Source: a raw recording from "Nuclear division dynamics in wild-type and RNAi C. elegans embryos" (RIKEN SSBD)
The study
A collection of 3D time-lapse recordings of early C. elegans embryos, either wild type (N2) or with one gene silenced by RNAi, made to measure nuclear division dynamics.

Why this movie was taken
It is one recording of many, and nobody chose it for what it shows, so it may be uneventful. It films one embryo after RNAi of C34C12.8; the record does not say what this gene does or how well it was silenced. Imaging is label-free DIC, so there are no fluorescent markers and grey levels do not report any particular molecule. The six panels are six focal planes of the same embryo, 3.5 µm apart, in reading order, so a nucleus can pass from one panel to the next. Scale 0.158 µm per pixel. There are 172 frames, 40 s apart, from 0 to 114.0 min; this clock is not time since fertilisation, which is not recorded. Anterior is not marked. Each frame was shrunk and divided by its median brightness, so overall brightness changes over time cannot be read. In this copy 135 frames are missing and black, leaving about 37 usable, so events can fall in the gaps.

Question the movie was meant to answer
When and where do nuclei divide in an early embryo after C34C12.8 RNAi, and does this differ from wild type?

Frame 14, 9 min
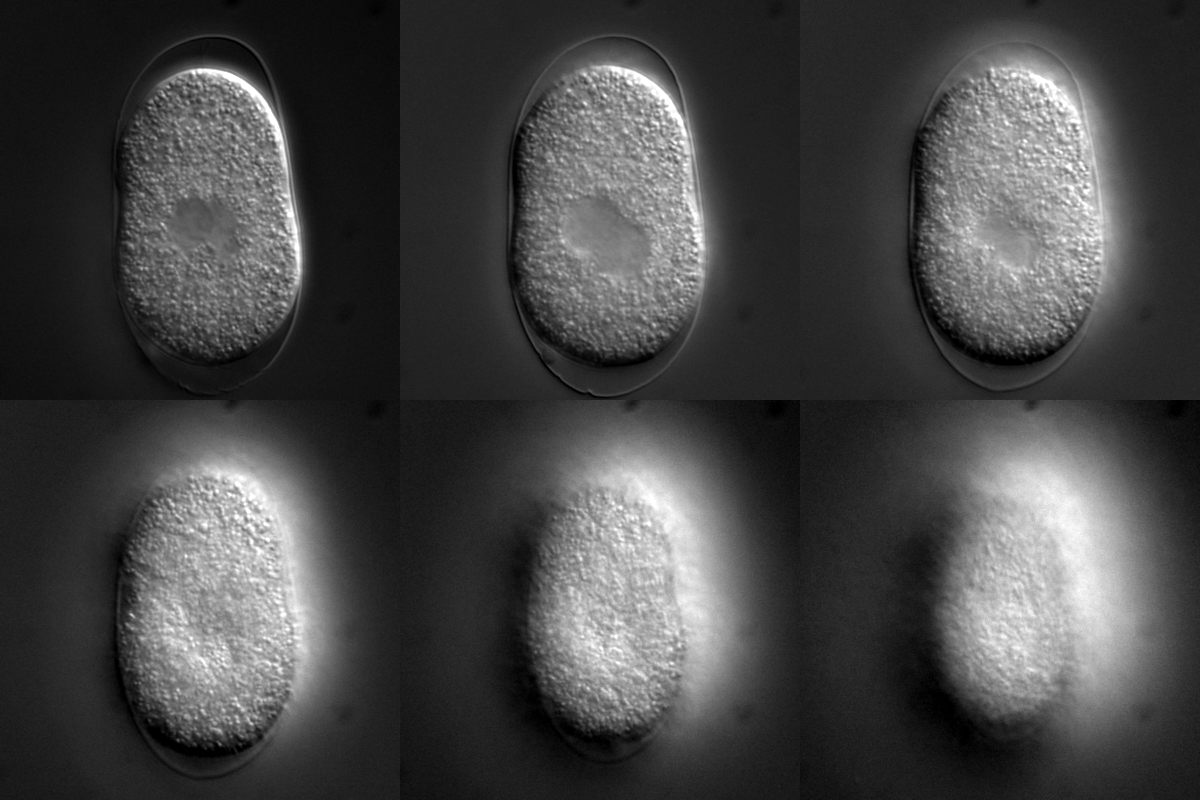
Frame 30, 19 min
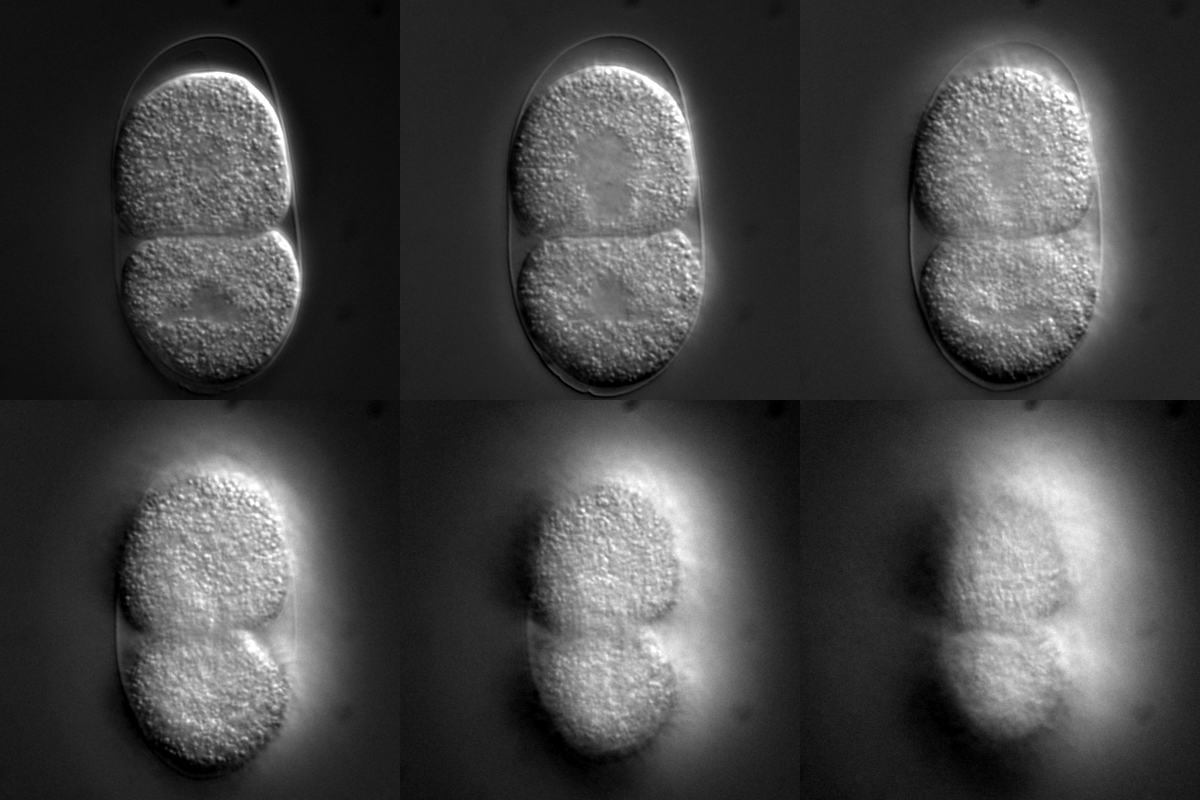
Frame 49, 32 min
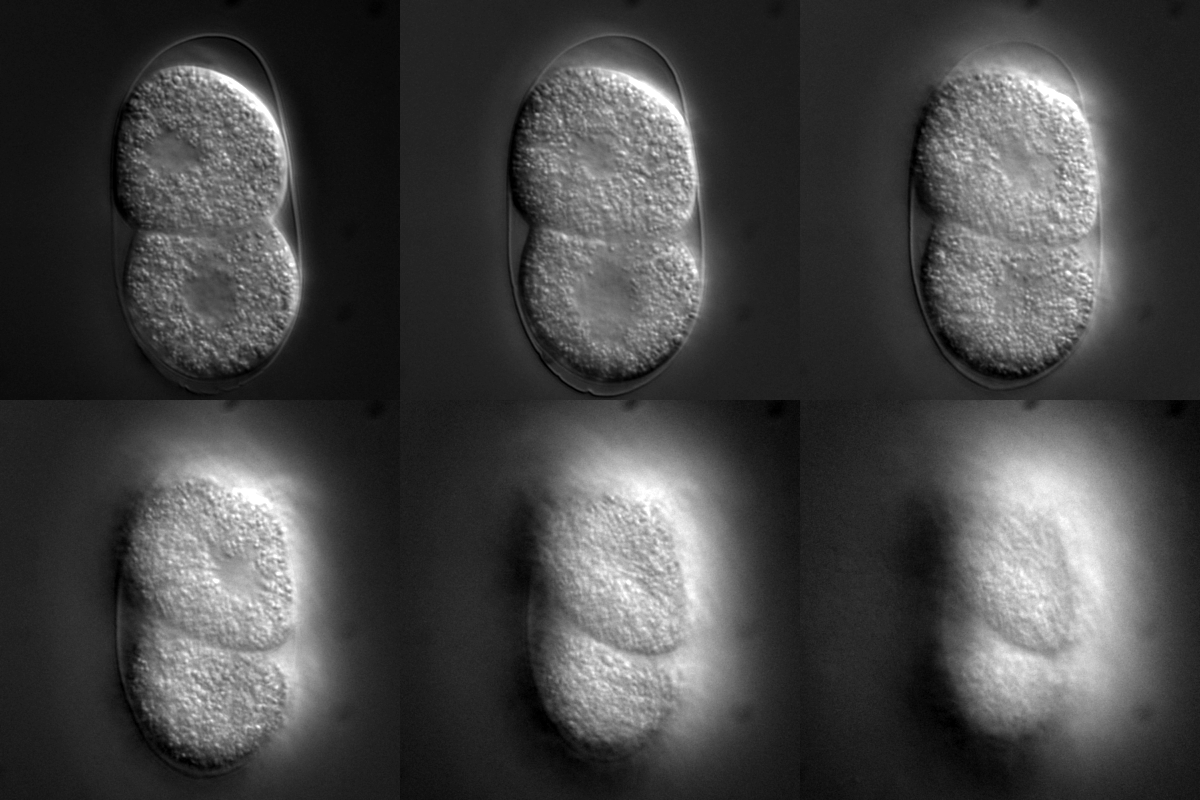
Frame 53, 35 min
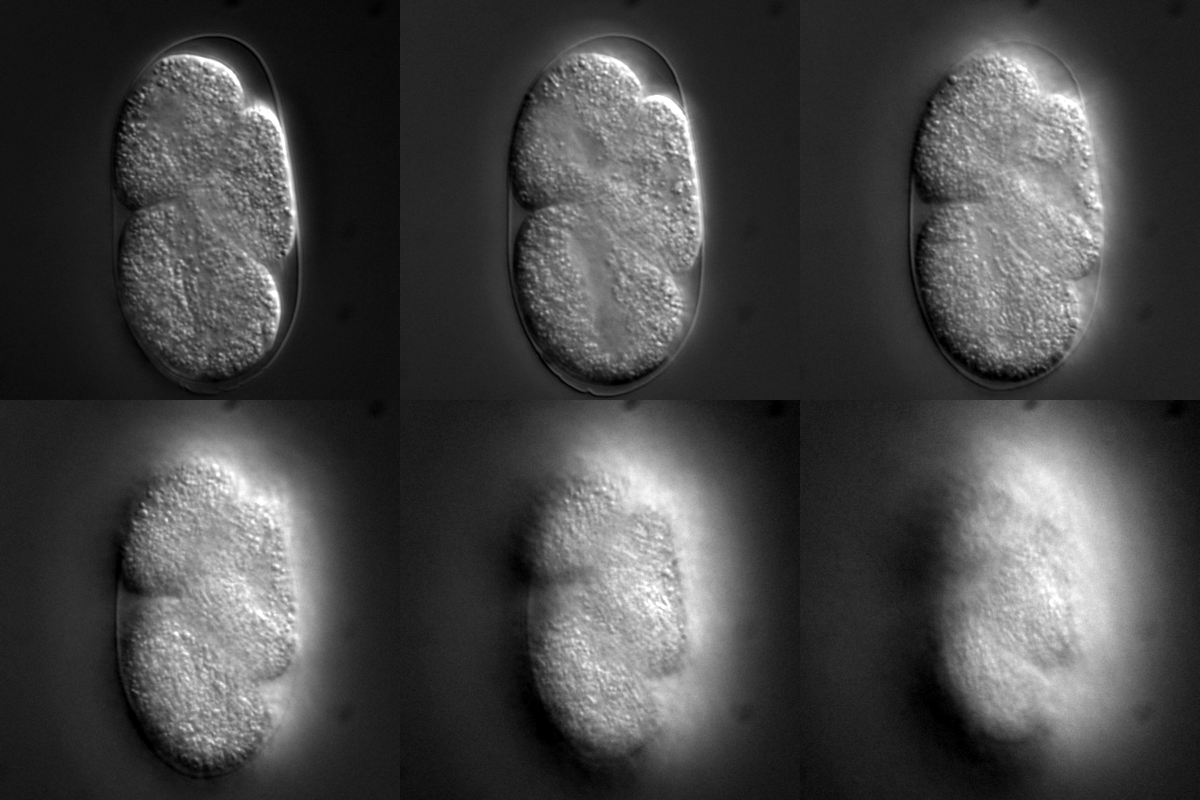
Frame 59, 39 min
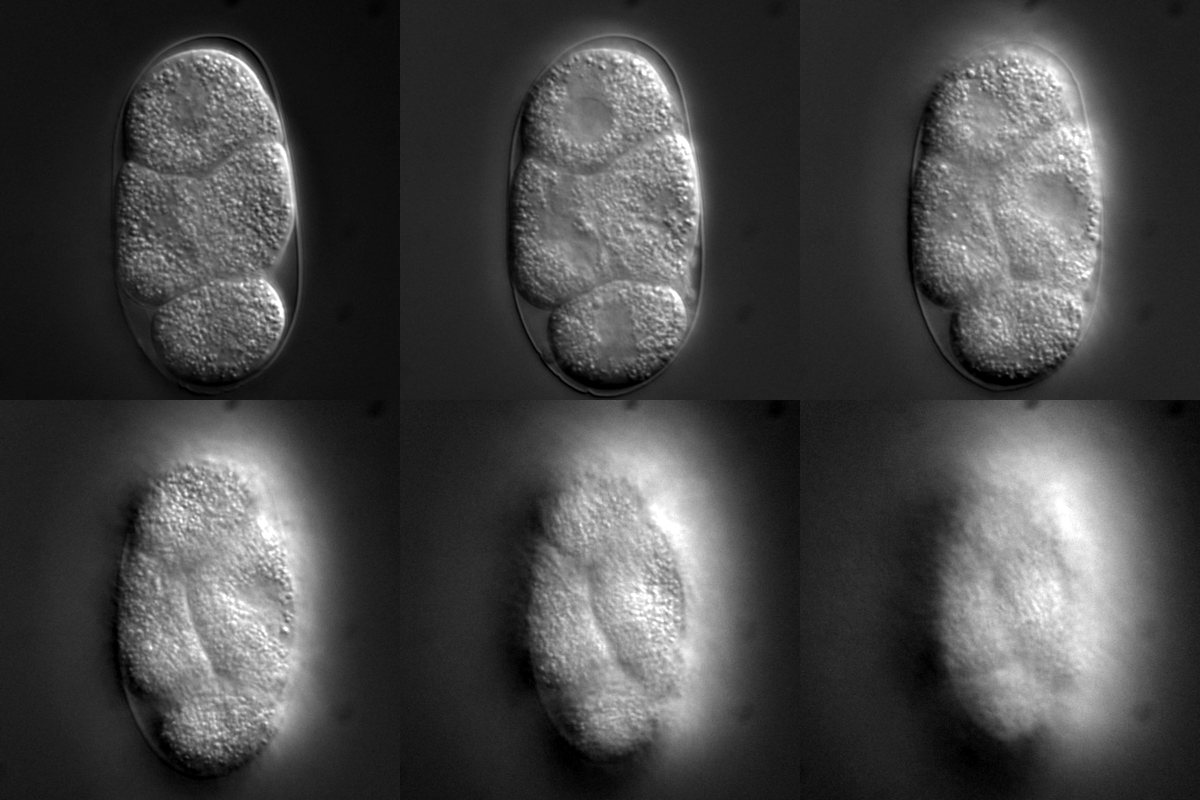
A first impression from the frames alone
Cell cycles are slow, but division order, axes and size asymmetries are kept. Seen: zygote envelopes probably broke down at 10-11 min, AB was in anaphase at about 32 min, ABa/ABp divided at about 50-53 min, EMS cleaved at about 56 min, and the next AB rounds fell at about 68-71 and 90-93 min. The earlier comparison gives 20-22 min against 15-16 in N2 for the first interval, 18-21 against 13-14 for the second, and 57-61 against 43-44 from zygote envelope breakdown to the round giving eight AB cells. AB still precedes P1, P2 is smaller than EMS, and EMS divides before P2. From memory, and needing a database check, C34C12.8 is annotated as a mitochondrial GrpE-like co-chaperone, which would help HSP70 import and fold mitochondrial proteins. Inference: mild loss of mitochondrial function could stretch every cycle while leaving PAR polarity and spindle positioning intact. Cooler recording, or N2 movies made years earlier, could do the same.

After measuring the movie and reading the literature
Slow embryo divisions, normal order, cause unknown
A worm embryo in which gene C34C12.8 was silenced went through its first divisions in the usual order but about a third more slowly than four of four normal embryos filmed years earlier, and since a slide a few degrees cooler could look the same, the gene cannot be blamed yet.

The tests that would assign a cause cannot be run on what was supplied: there is no same-session control, mock RNAi embryo, temperature log or knockdown measurement, and my scoring was by eye and not blind.

What is seen is an embryo that divides in the normal order but late. The zygote's envelopes dissolve at 10.0-11.3 min. AB is in anaphase by 32.0 min while P1's nucleus is intact; P1 follows by 34.7. ABa and ABp reach anaphase between 50.0 and 52.7 min, EMS divides near 56 ahead of the smaller P2, and further AB rounds fall near 69 and 90 min. Axes and sizes look normal but were not measured.

In four of four N2 embryos, zygote breakdown to AB anaphase takes 14.6-15.7 min and AB to ABa/ABp 13.4-14.2. The main embryo takes 20.0-22.0 and 18.0-21.4 min, with no overlap. Its zygote-to-sixteen-AB-cell time is 77-83 min against about 59-63 in N2.

Some measurements count against a uniform stretch. The main embryo's third interval is only about 1.2-fold long by best reading and is poorly bounded. The second RNAi embryo is probably 1.2-fold slow, but its hard brackets overlap N2 everywhere except zygote to sixteen AB cells (64-77 min), where the margin is about 1 min. 

Could the data handling create this? Projection and averaging cannot, because the panels are separate focal planes and intervals do not depend on brightness. Excerpting can: 135 and 133 black frames widen every bracket, and a dozen minutes can separate usable frames. It cannot explain the main embryo's first two intervals, whose brackets already include the gaps. A wrong 40 s clock could, and pixels cannot test it.

The cause is open. Cooling slows the cycle by Arrhenius kinetics while division asymmetry is temperature-independent within the thermal range (PMC4415524). My estimate is that 2-4 C below 22 C would suffice. A paper with the same recording recipe used 22 C (PMC1175842), but this record states no temperature, and file names put the N2 movies in 2003 and the RNAi movies in 2006 and 2008. In the gene's favour, both RNAi embryos read slow and N2 is tight. The mitochondrial GrpE annotation remains an unverified recollection.

The next test is to time other-gene RNAi recordings from December 2006 and March 2008. If they reach eight AB cells about 44 min after zygote breakdown, the gene is implicated; if they take 52-60, the slowness belongs to the session.

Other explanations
1. Loss of a mitochondrial GrpE-like co-chaperone slows the embryo (about 35%, part of the 45%). For: general slowing with polarity apparently intact fits an energy deficit. Against: gene identity not confirmed in any source found; no ATP, potential or knockdown data; passages on respiratory-chain RNAi do not report longer cycles.
2. General RNAi treatment or maternal health (about 10%). For: no mock RNAi control. Against: nothing here tests it.
3. Replication-checkpoint delay (below 5%). It would lengthen P1 disproportionately (established knowledge). Against: P1 lag is at most 3.4 min, versus about 2 min in N2 by eye; a modest excess is not excluded.
4. Mounting stress, compression or light damage (below 5%). Usually progressive; here the first interval is already long and later factors do not grow.
5. Wrong frame interval or dropped time points in RNAi files (below 5%). Metadata say 40 s for all; not testable from pixels.
6. Misread events in frame gaps. Excluded for the main embryo's first two intervals, whose hard brackets do not overlap N2; not excluded for its third interval or for the replicate's individual intervals.

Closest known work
Nearest: PMC4415524 (opened), first-cell-cycle timing by DIC across temperatures. Same: duration follows Arrhenius kinetics within the thermal range, while division asymmetry and fraction of time in mitosis are temperature-independent, matching 'slow but otherwise normal'; it also depletes atp-2, cyc-1 and nuo-1. Differs: the passages read report lethality, respiration, size and shape for those RNAi embryos, not cycle length; C34C12.8 did not appear in the passages returned.
PMC1175842 (opened): N2 DIC at 22 C, 40 s, 56 planes, 2 h; likely protocol for these N2 movies (inference).
PMC4309120 (opened): cycle duration versus cell volume; ima-3 RNAi lengthens cycles with order kept, but progressively and for another gene.
PMC12987570 (opened in part): GrpE-like factors; no worm embryo passage returned.
PMC8438586 (opened): mitochondrial potential in adult worms; no embryo timing.
Left as new: only that two C34C12.8 RNAi embryos read slow against old N2 controls.

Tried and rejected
- A uniform stretch of all cycles: narrowed. The first two intervals in the main embryo are clearly long; its third is about x1.2 by best reading and unconstrained between 58.7 and 68 min.
- Normal pace in the replicate after the four-cell stage (interval about 15 min) was my first reading, which counts against uniform slowing. EMS and P2 stages in the same frames place the ABa/ABp division earlier, giving about 17 min; this is a judgement, not a bracket.
- N2 16-AB benchmark of about 60 min from two embryos: widened to 59-63 after including the other two, which leaves the replicate only about 1 min clear.
- Automated division detection was not attempted (37 sparse frames).
- Database paper and gene identity were not found.

